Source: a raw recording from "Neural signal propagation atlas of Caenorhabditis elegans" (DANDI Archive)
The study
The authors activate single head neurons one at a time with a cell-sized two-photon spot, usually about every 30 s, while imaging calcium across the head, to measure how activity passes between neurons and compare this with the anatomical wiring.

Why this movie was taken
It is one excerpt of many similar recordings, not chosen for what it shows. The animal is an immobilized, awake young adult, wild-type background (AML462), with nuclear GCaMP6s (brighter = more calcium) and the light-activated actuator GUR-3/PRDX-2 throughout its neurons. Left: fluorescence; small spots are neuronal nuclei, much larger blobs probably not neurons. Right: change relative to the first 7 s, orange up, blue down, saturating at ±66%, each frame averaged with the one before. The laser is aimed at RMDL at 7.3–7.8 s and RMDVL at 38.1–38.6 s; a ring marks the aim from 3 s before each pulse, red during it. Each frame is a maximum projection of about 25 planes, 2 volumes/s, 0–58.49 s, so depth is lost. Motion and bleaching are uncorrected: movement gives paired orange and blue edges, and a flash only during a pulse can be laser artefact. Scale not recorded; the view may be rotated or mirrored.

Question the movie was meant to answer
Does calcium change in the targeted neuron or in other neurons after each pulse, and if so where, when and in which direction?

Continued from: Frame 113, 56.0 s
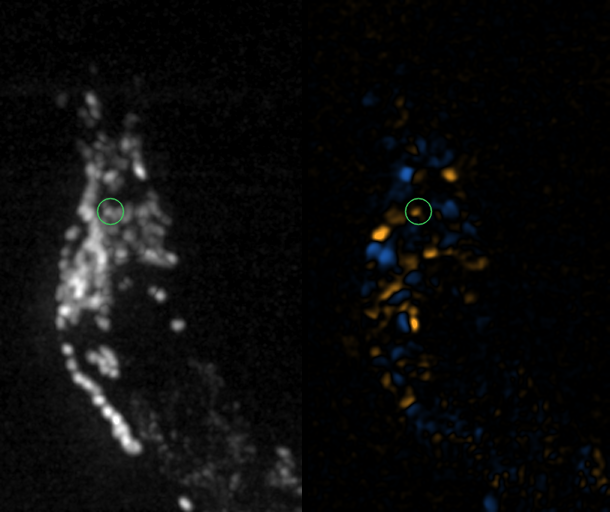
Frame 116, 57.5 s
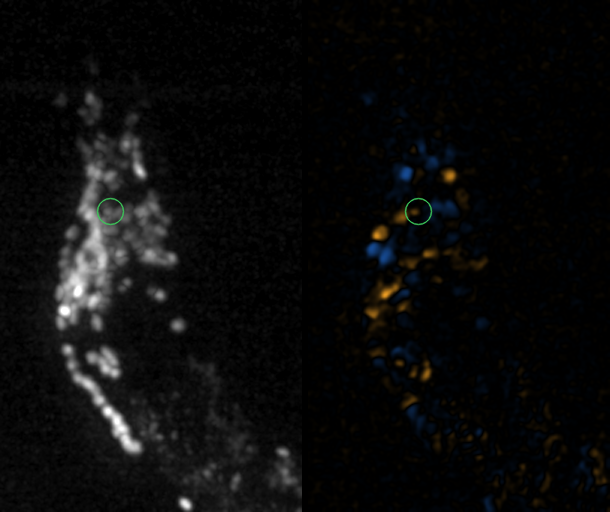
The head shifts slightly once more, while the longest-lived calcium states hold. The posterior nucleus had jumped sideways for a single volume at 56.0 s and is already back by 56.5 s, its edges lingering only through averaging, so this was a brief twitch. Fine bright and dark edges then appear around the small cluster of nuclei behind it, so that apparent rise is probably displacement rather than new activity. The ventral-side nucleus regains brightness from 56.5 s as RMDVL's position weakens, again fitting a small depth shift.

RMDVL's position still averages above its resting level about 19 s after the pulse, but the swings are nearly as large as the rise. A slow, weak response to the light, later network input and spontaneous activity all remain possible.

The neuron ventral of the possible RMDL weakens slightly from 57.0 s but stays clearly raised, a drop no larger than earlier movement-related dips. Its two low neighbours and the opposed anterior pair also persist. These states were established before RMDVL's pulse, so they probably reflect ongoing network or intrinsic activity rather than spread from it.

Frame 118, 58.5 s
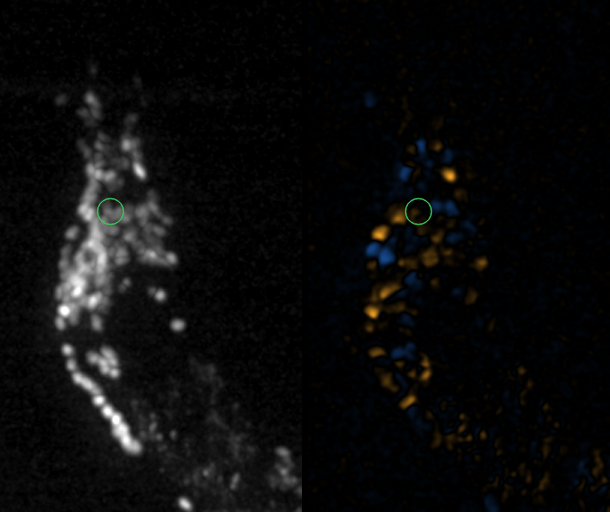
The head is settling through another small shift as the recording ends, and RMDVL's modest late rise is still uncertain but not gone. Its signal falls close to baseline at 58.0 s and recovers at 58.5 s, while isolated posterior nuclei also change: one returns to baseline from below and another brightens. The ventral-side nucleus stays bright throughout, so the shifts are not a strict alternation between two positions; the tissue is probably sampled at several slightly different depths. Brightening of mid-ganglion nuclei and the cell bordering RMDVL at 58.5 s could share that cause.

The neuron ventral of the possible RMDL stays raised and its two neighbours low, so these states are robust. The low anterior nucleus recovers part of the way toward baseline over the last second, but a single shift may explain that.

Overall, neither target responded promptly, but a nucleus within each ring rose about 6–8 s after its own pulse. The edge cell's transient after the first pulse and the dorsal-side transient after the second remain candidates for spread, although the dorsal neuron also rose well before the second pulse. Single trials cannot distinguish any of these from spontaneous activity.

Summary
Head neurons in *C. elegans* exchange chemical and electrical signals around the nerve ring, and nuclear GCaMP6s reports their slower calcium changes. Light acting on GUR-3/PRDX-2 should depolarize the target. Ongoing activity was already changing before stimulation. RMDL flashed by about 70% in one volume at 7.5 s and was at baseline in the next, so most of the flash was probably laser light. A neuron at the ring's edge then ramped up from about 11.5–12 s to roughly three times its resting brightness and had largely faded by 30.5 s. A nucleus inside the ring, possibly RMDL, rose from about 14 s, doubled by 21 s and declined slowly, reaching baseline by about 50 s. The strongly raised nucleus from 36 s to the end is a different cell, just ventral of RMDL, which had a first transient at 9–16 s and a second, lasting rise from 28.5 s. RMDVL barely changed at 38.5 s, but a nucleus in its ring rose modestly from about 46 s. A dorsal-side neuron had two transients, at about 14.5–37 s and 40–51 s. Brightness flicker shared across the head, probably from small depth shifts, repeatedly mimicked activity.

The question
The movie answers this only partly. Neither target shows a prompt calcium response beyond the laser flash. A nucleus within each ring does rise later: RMDL's by about 100%, starting 6–7 s after its pulse, and RMDVL's by about 40% on average, starting 7–8 s after. In other recordings from this study, several targets began rising about 1–4 s after the same kind of flash, so slow direct responses are plausible here but unusually late. Elsewhere, the edge neuron starts about 4 s after the first pulse. The dorsal-side neuron starts 1.5–2.5 s after the second, but its earlier transient shows it can rise without that pulse. Two decreases begin around the first pulse: an anterior nucleus falls by about half within 10 s, and one behind the ventral neuron drops by a quarter within 2 s, later by half. No clear decrease starts with the second pulse. One trial per target cannot separate these from spontaneous activity.

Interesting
First, both in-ring nuclei were flat before their pulses and rose after similar delays. Slow actuator kinetics, recurrent input or coincidence could explain this. I am confident of the RMDL-ring rise, moderately confident of the weaker RMDVL one, and unsure of the cause. Repeating randomized real and sham pulses, with NeuroPAL identification, would test it.

Second, neighbouring neurons around RMDL rose at different times and kept opposite states: two low nuclei lie beside the raised ventral neuron, and one anterior nucleus stayed high while another was low. Reciprocal inhibition or intrinsic bistability, known for RMD (PMC6602206), is possible, but some "low" cells may simply have been active during the baseline. My confidence is high for persistence and low for inhibition. Longer baselines and silencing one partner would test it.

Third, shared flicker affects most nuclei, some in opposite directions, although the head drifts sideways by less than a twentieth of a nuclear diameter. Similar shared flicker occurs in other recordings from this study, so depth sampling or slight body movement is likelier than anything specific to these pulses. One posterior nucleus also jumped by about half its width for single volumes at 17, 20, 22, 30, 45.5 and 56 s, as in brief local twitches of unknown cause. A calcium-insensitive nuclear marker, with and without a paralytic, would separate movement from calcium.

